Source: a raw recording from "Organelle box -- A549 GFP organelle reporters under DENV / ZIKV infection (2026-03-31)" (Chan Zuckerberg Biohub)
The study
Live human A549 lung adenocarcinoma cells, each well carrying one GFP-tagged organelle marker, were imaged in 3D every 6 h on a spinning-disk confocal, in two uninfected wells and under Dengue or Zika virus infection. The collection lets organelles and cell appearance be compared between infected and uninfected cells over time.

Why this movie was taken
It is one field of an uninfected control (well B4), with no virus added. With the PEX3 marker there are 17 uninfected fields (wells A4, B4) and 9 Dengue fields (well C4). Left panel: GFP-PEX3, marking peroxisomes, as a maximum projection that may not span the full cell depth; gamma 0.7, fixed contrast, brightest parts can saturate. Right panel: label-free phase of the same field, one plane, reconstructed from brightfield. Scale 0.352 µm per pixel. Only 4 frames, at 0, 6, 12 and 18 h after the first frame, so cells may move, divide or detach unseen between frames. No correction for bleaching, drift or focus was added. Fields of one well may overlap and are not independent replicates. The field was not chosen for what it shows and may be uneventful.

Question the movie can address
Without virus, what do the number, brightness and distribution of peroxisomes, and the cells' shape and density, look like over 18 h, and does anything change?

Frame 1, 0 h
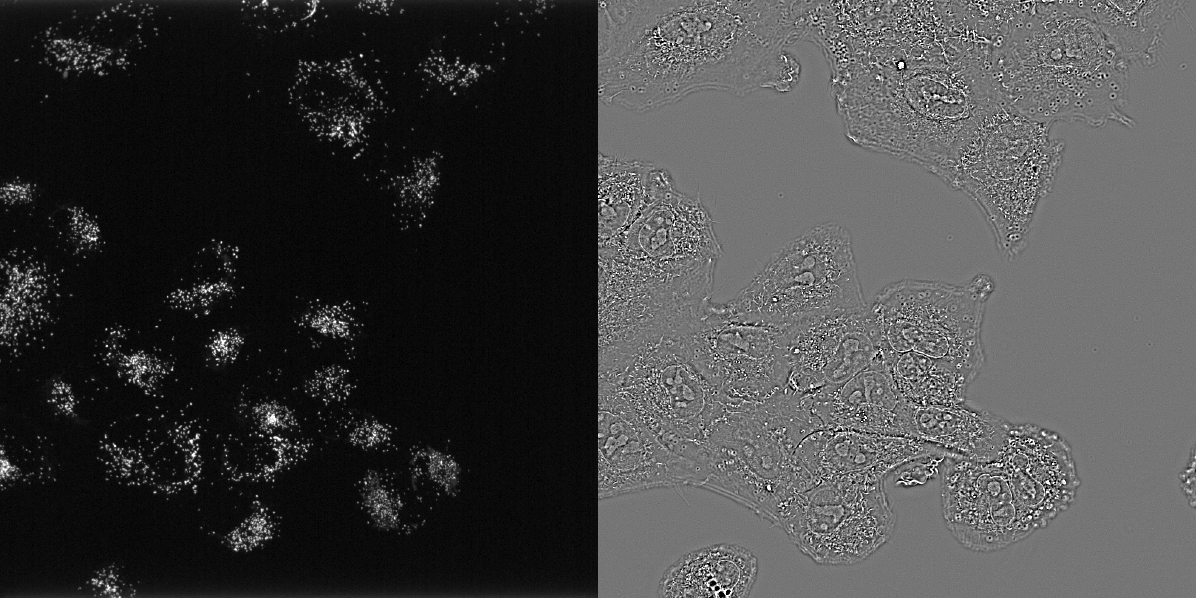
These A549 cells, an epithelial line from a lung adenocarcinoma, carry many peroxisomes, small single-membrane organelles that shorten very-long-chain fatty acids, begin ether-lipid synthesis and handle hydrogen peroxide. PEX3 sits in their membrane and docks PEX19, which delivers other membrane proteins, so GFP-PEX3 reports where peroxisomes are, not how active they are. In other work, peroxisomes arise by growth and fission, travel along microtubules and are removed by pexophagy. They also host the antiviral adaptor MAVS, and flavivirus capsid proteins can bind PEX19 and lower peroxisome numbers. This uninfected field asks how much the population shifts without virus.

At the start, the cells form flattened epithelial islands with thin lamellae spreading onto bare substrate, so they have room to migrate and divide. Nuclei with prominent nucleoli indicate interphase, and no cell is clearly in mitosis. One isolated, compact cell holds several large vesicles or droplets.

Nearly every cell contains many separate PEX3 puncta and little diffuse signal, as expected if the marker is inserted in peroxisomes. Most puncta crowd beside the nucleus, probably around the microtubule-organising centre, while some larger cells spread them around a dark nuclear area. Peroxisome abundance and packing therefore already vary between neighbours without infection.

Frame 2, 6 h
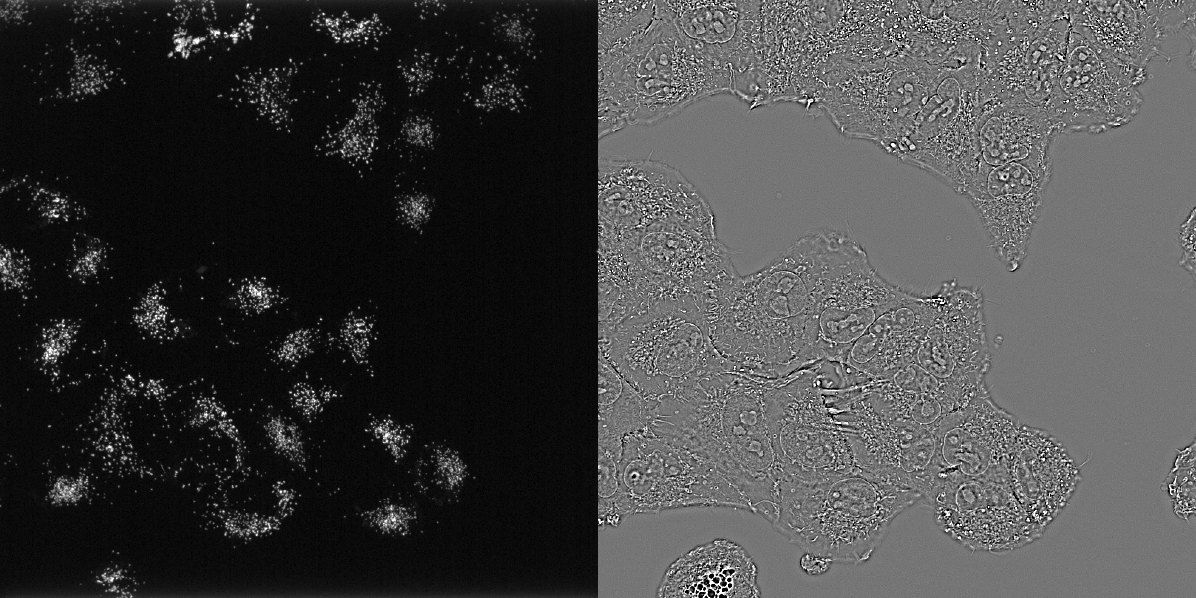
The islands become more crowded while their peroxisome populations stay intact, as expected of healthy, growing cells. Division is now the likeliest source: along the free edge of the upper island, three single nuclei have been replaced by three close pairs, including two abutting nuclei in the tapered tip, each with its own PEX3 cluster. In all three places each new cluster carries less signal than the single one before, about half to three-quarters, as if one peroxisome pool had been split between daughters. No mitosis was caught and six hours is a long gap, so cells migrating in from outside the field could also contribute.

Within cells, the peroxisomes remain discrete puncta with little diffuse signal, so GFP-PEX3 still appears membrane-bound. Most clusters remain juxtanuclear, but larger cells in the lower island still spread theirs in arcs around nuclei, so neighbours continue to differ. One group at the upper edge is brighter and clumpier, perhaps from overlapping organelles in a thicker cell.

The vacuolated cell keeps its PEX3 cluster and its visible part now holds about sixteen vesicles or droplets rather than four or five. The cell is cut by the field's edge and has shifted about 2 µm inward, so a few may only have come into view. This may be lipid storage or vacuolation from stress; without a lipid or endosome marker, the two cannot be separated.

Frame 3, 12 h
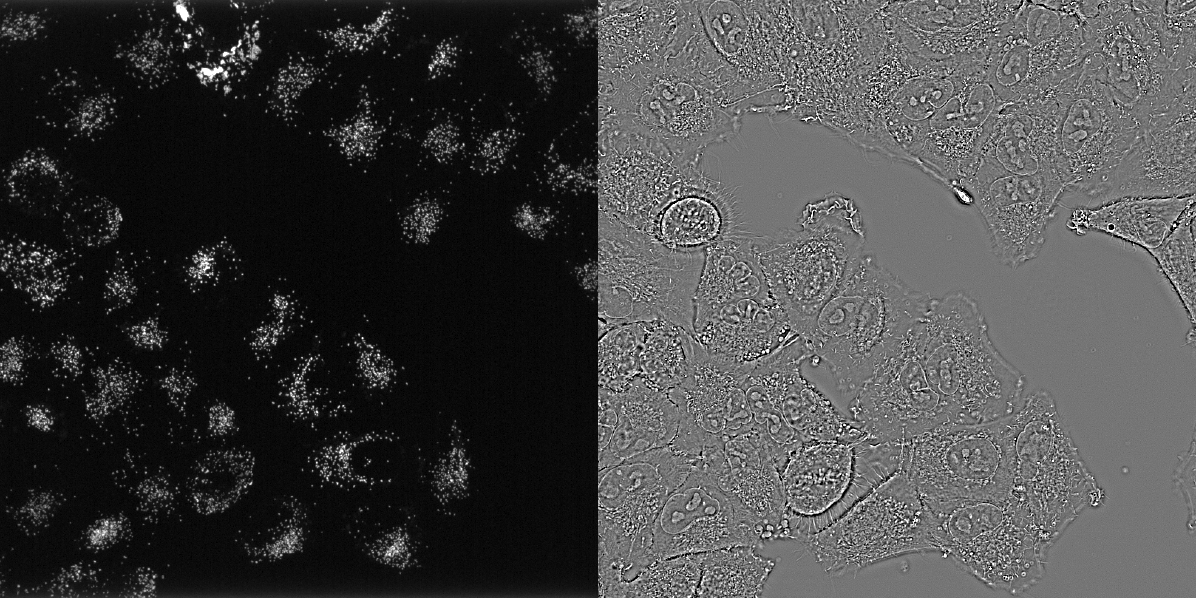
The field now shows direct signs of proliferation. Two cells in and beside the lower island have rounded up, with sharp, refractile borders, no visible nuclear envelope and fans of retraction fibres still holding them to the substrate, as in mitotic rounding. In the larger one, PEX3 puncta surround a dark gap that coincides with a central band of coarse granules, probably condensed chromosomes; in the smaller, about four-fifths of the signal lies in the half facing bare substrate. In other work on HEK293 and HeLa cells, peroxisomes gather at both spindle poles (PMC2633614); two such groups are not evident here, so equal sharing is not shown. The mitotic stage is unknown; detachment is less likely given the intact puncta and anchored fibres.

Deeper in the lower island, two compact cells press together along a dark cleft where one spread cell lay before, each with its own PEX3 cluster: probably recent daughters. The islands have expanded and joined along one side, raising cell cover from about 64% to 79% of the field, and cells have also entered from outside on the open side, so migration contributes too. Interphase cells keep discrete puncta.

The clumpy cell at the upper edge is brighter and partly saturated. Its neighbourhood looks flat, weakening my thick-cell explanation; in other mammalian cells PEX3 overexpression clusters peroxisomes and triggers their autophagy (PMC8147788), so high expression is possible. The vacuolated cell is no longer recognisable, its fate unseen.

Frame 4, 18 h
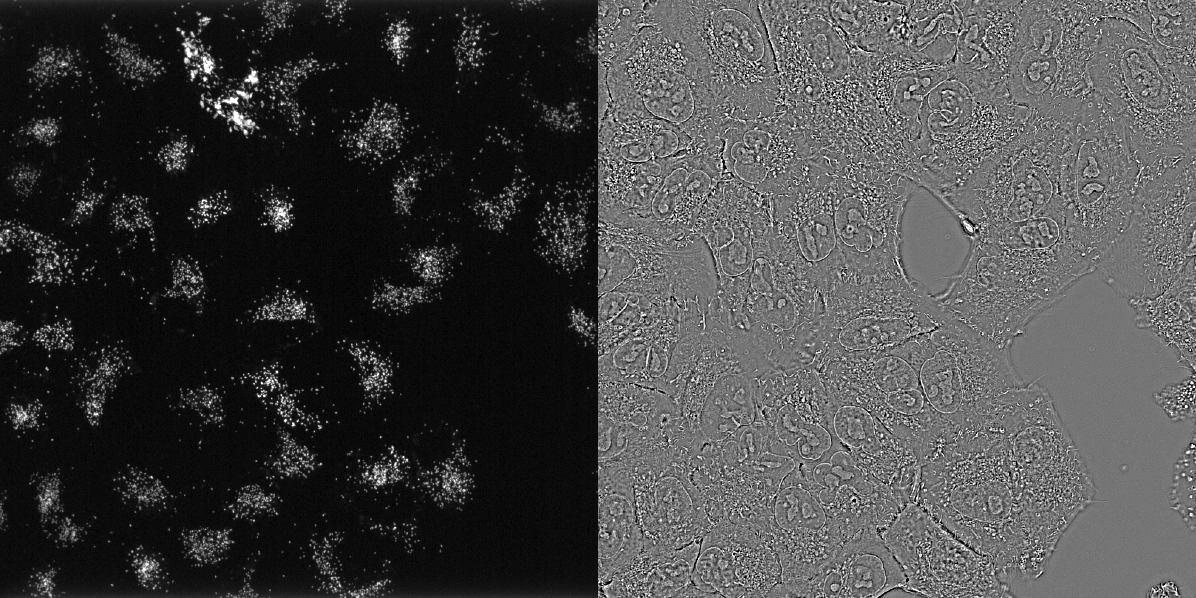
The two islands have fused across most of the gap between them, turning scattered patches into a nearly continuous epithelial sheet that covers about 90% of the field, up from 79%. Cells now fill the former channel, leaving a small cell-free pocket with a smooth, curved border and an open area at the sheet's edge. Migration and spreading probably closed the gap, with division adding cells. Neither rounded cell remains, as expected if they divided and respread, but their daughters cannot be identified with confidence.

Compact PEX3 clusters occupy the newly covered ground, so cells keep their peroxisomes as they spread there. Puncta remain discrete and similarly bright, mostly juxtanuclear; in one cell they end abruptly along the nuclear border. Puncta per unit of cell-covered area have barely changed since the start, so cell number and cover change far more over 18 h than peroxisome abundance or organisation.

More of the clumpy cell is now visible. Its large, saturated lumps persist within the flat sheet beside ordinary puncta, favouring peroxisome clustering, perhaps from high PEX3 expression, or aggregated marker over thickness. It is the only such cell seen in this field, so an outlier of this kind can arise without virus.

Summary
A549 cells grow as an adherent epithelium, and each maintains peroxisomes that its daughters must share. GFP-PEX3 shows where these organelles lie, not how active they are. At 0 h, separate islands with thin lamellae bordered bare substrate, and nearly every cell held discrete PEX3 puncta, usually beside the nucleus, probably near the microtubule-organising centre. By 6 h three single nuclei along the upper island's edge had become three close pairs, each new cell with a smaller PEX3 cluster, probably daughters; a clumpy, bright PEX3 group was clear at the upper edge. At 12 h two cells had rounded on retraction fibres, as in mitosis, another compact pair looked newly divided, and the islands had begun to join. By 18 h the cells formed a nearly continuous sheet with a small enclosed gap, and neither rounded cell remained. Division, migration and spreading probably all contributed. Peroxisomes stayed punctate throughout, so the population grew while most cells kept a similar organelle organisation.

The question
The movie answers this partly. Cells per field clearly rise: by eye, PEX3 clusters increase from about 26 at 0 h to about 46 at 18 h, counting cells cut by the edge, while cell cover grows from about 58% to 90% of the field. Packing within the covered area therefore rises only modestly. Cell shape changes mainly through spreading, with temporary rounding at 12 h. Resolved puncta rise about 1.7-fold, in step with cell number, so puncta per covered area and their typical brightness barely change; most remain discrete and juxtanuclear in all four frames, with wider arcs in some larger cells. The main exception is the clumpy cell, clear from 6 to 18 h. True peroxisomes per cell were not measured, because dense clusters, projection and saturation hide some, and six-hour gaps hide events. Three other uninfected fields likewise fill in while keeping punctate peroxisomes, but a few fields cannot represent the wells or show what virus does.

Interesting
1. The two rounded cells at 12 h arrange peroxisomes differently: one has puncta around a dark gap over a granular, plate-like band, the other has about four-fifths of its PEX3 signal in one half. In HEK293 and HeLa cells peroxisomes gather at both spindle poles (PMC2633614), which is not evident here. I am fairly confident of mitosis, less so of the arrangement's cause, since stage and viewing angle could explain it. Imaging every few minutes with DNA and tubulin markers, then counting puncta in daughters, would test whether sharing is equal.

2. One cell carries large, saturated PEX3 lumps from 6 to 18 h; no comparable cell appeared in three other uninfected fields. High PEX3 expression may cluster its peroxisomes, as PEX3 overexpression does in other cells (PMC8147788); enlarged peroxisomes or aggregated protein are alternatives. The outlier is clear, its cause uncertain. Endogenous PMP70 and catalase staining, electron microscopy and graded PEX3 expression would separate these, and matter when scoring infected cells.

3. A compact cell cut by the field's edge shows about sixteen large vesicles or droplets at 6 h against four or five at 0 h, while keeping its PEX3 cluster. Lipid storage and stress vacuolation both fit, and its later fate is unknown. The gain is probable, since only part of the cell is in view; its identity is not known. BODIPY, LAMP1 and viability dyes with frequent imaging would distinguish them.

